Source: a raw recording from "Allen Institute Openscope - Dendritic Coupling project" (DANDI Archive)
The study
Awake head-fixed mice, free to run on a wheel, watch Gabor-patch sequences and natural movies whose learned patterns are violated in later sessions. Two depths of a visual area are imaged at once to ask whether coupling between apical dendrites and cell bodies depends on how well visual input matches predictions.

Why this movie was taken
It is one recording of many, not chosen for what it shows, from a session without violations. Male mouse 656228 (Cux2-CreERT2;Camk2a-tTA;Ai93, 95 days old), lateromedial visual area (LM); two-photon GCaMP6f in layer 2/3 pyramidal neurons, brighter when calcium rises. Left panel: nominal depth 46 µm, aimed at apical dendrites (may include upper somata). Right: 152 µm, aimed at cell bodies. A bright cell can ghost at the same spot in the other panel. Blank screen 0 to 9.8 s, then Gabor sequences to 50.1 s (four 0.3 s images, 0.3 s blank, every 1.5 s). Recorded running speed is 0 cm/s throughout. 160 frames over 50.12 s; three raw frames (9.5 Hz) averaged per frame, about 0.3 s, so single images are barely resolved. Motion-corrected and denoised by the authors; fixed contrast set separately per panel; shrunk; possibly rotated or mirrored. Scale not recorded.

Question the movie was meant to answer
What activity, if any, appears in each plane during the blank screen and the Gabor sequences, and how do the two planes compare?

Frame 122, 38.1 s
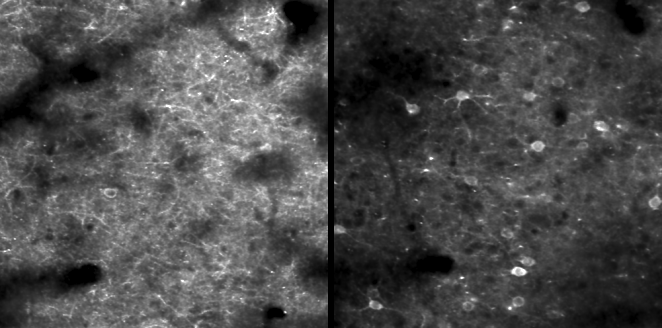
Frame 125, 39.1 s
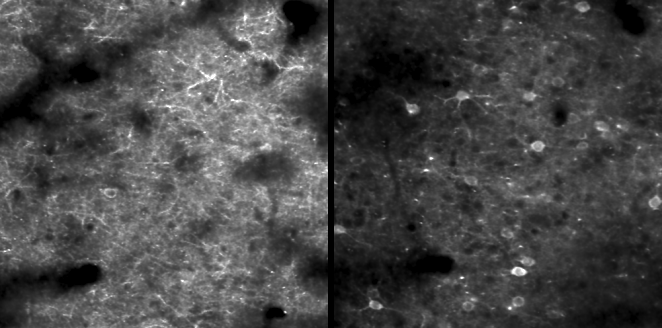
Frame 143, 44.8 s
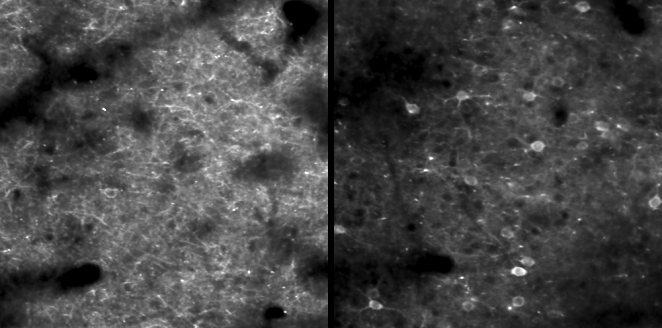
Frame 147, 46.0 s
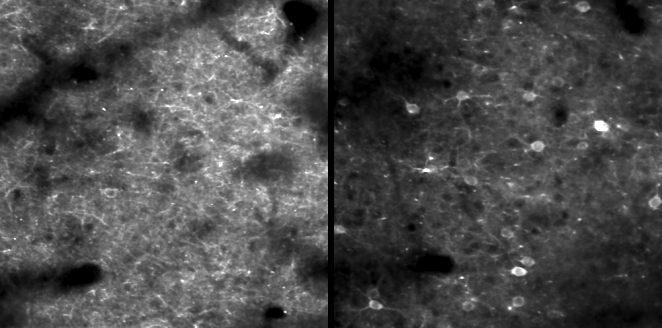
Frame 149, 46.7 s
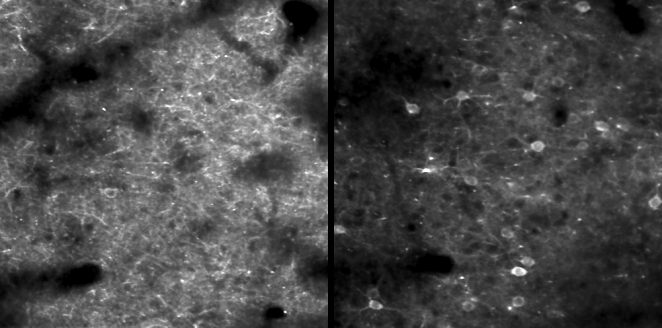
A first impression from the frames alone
A neuron repeats near each sequence boundary, with rises that begin in the blank gap or at its end, not after the first image. Seen: somatic calcium peaks near 38.5, 40.0, 41.3, 42.9, 44.4, 46.0, 47.6 and 48.9 s, about 1.5 s apart. With starts taken as 9.8 s plus multiples of 1.5 s, the soma is already up in the frames at 38.1, 39.7 and 45.7 s, at or slightly before the nominal starts (38.3, 39.8, 45.8 s). Established: visual latency and GCaMP6f rise time both delay the signal. Inference: the best-matched drive may be the last image, its offset, the blank gap or anticipation of the next sequence, rather than the first image. Anticipation or offset signalling would bear directly on the study's prediction question. Frames of about 0.3 s and the nominal onset leave roughly one frame of doubt, and the run was picked out afterwards.

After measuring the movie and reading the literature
Neuron fires as each picture sequence begins
One visual-cortex neuron stayed silent through about 19 repeats of a picture sequence and then lit up once in each of the last 8, around the moment the pictures return after the blank, with the same timing a week later; the recording is too coarse to say whether it answers the first picture, the preceding blank, or anticipates.

A layer 2/3 neuron in visual area LM shows no transient in 19 Gabor sequences, then brightens once in each of the last 8 of 27. Seven of those eight pass a fixed rise threshold. The first reader saw this correctly: peak times agree and the best period is 1.51 s. Motion, repeated frames and bleed-through from the upper plane do not explain it. Heights are underestimates because pixels saturate.

What cannot be settled is which event drives it. Each movie frame averages about 0.3 s, and whether a label marks the frame's start, centre or end is not recorded. If it marks the start, the three frames offered as early run past the onset of the first image, 0 of 12 frames wholly inside the blank rise, and all 7 onsets here share a latency of +0.05 s. If it marks the centre, 5 of 12 in-blank frames rise and the shared latency becomes -0.06 s; if the end, -0.16 s, where an OFF response to the last image fits better than a response to the first. Averaging could therefore have produced the apparent head start, or hidden a real one. Rounded event times and the authors' denoising add to the doubt. The excerpt also matters: 50 s were cut from a much longer session, so the 0-of-19 then 8-of-8 switch may be unremarkable.

The same soma can be found by registration in a clip from a week later (r=0.90). It responds to 10 of 34 sequences, at the same mean phase. Phase locking survives an interval-jitter test in both clips (p=0.0003 and 0.0001). I inferred where the first image falls in that clip. Against a simple first-image response, onsets there are about 0.05 s earlier, only 7 of 10 fit a normal latency even under start labels, and the cell also fired three times during the blank screen of the main movie.

I favour an ordinary, intermittent response to the start of the sequence (about 65%), with an OFF response next (about 20%) and anticipation unlikely (about 6%). Cause and mechanism are untested. No omitted first image, gaze, pupil or orientation record is available. One cell in one mouse does not define a class.

The nearest paper opened, PMC10849505, reports V1 cells active after gray onset and cells ramping toward the next sequence, the ramp being present before training. So even an early rise would not by itself show learned prediction. What is left as new is one LM example, kept for a week. No paper on this dataset was found. Raw 9.5 Hz traces against logged image onsets would decide it.

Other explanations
1. OFF response to image D ending / blank onset: about 20%. At -0.2 s re A it fits 1 of 7 and 4 of 10 onsets under start labels, 5 of 7 and 6 of 10 under centre labels, 6 of 7 and 8 of 10 under end labels. A fixed clock error would repeat in both sessions, so replication does not exclude it. Against: kernel fits at -0.15/-0.25 s leave about 30-66% unexplained in the main movie against 4-13% near 0 (start labels).
2. Anticipation of A: about 6%. Needs an omitted A, absent here; in-blank rises 0 of 12 (start labels) or 5 of 12 (centre). 
3. Late response to D: about 3%; needs about 0.6 s latency under start labels.
4. Spontaneous or internally rhythmic bouts: about 5%. Against: jitter p=0.0003 and 0.0001. For: 3 blank-screen transients whose extrapolated brackets (0.04..0.36, -0.20..0.12, -0.29..0.03 s) fall near the same phase; n=3, found afterwards.
5. Light leak, motion, crosstalk, neuropil contamination: about 1%. Local soma-shaped signal, silent 28 s under the same display, shift <=0.05 px, surround changes of only a few per cent. Neighbouring tissue does co-vary (r=0.78), which may be local activity or scattered light from this soma.
WHY IT SWITCHES ON at 38 s (state, gaze, eyelid, orientation) is untested.

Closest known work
Nearest: PMC10849505 (opened). Mouse V1 L2/3, ABCD gratings with 800 ms gray. Cells active ~300 ms after gray onset, and a population ramping up to the end of gray that looks anticipatory but is present at baseline and does not change with training. Same: L2/3 calcium and activity around the gray/sequence boundary. Differs: V1, gratings, longer gray, many trials. Left as new here: only one LM cell, its bout of 8 of 8 after 0 of 19, and the same phase a week later.
PMC10192216 (opened): same A-B-C-D-G 1.5 s Gabor design in V1; many ROIs respond to stimulus onset; onset and offset transients. Differs: V1; no LM cell like this described in the passages read.
PMC10860604 (opened): violation responses over days in V1; about D/U images, not sequence start.
PMC7043888 (abstract only): a lead, not used as a test.

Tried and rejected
Plane-mean locking as a clock check: the deep plane peaks at phase 0.19-0.21, but it shows no clear locking from 10 to 37 s and the last bout barely exceeds the largest control, so it cannot calibrate timing. Cells locked to the cycle in other movies: few and mixed in phase. Frame-shuffle p ignores autocorrelation; replaced by interval jitter. My earlier statement that the seven main onsets fit one latency does not extend to 4988 (8 of 10), and that latency moves with the label convention. Blank-screen phase coincidence: n=3, not claimed. Searches on response latency and denoising gave nothing usable; those points rest on general knowledge.

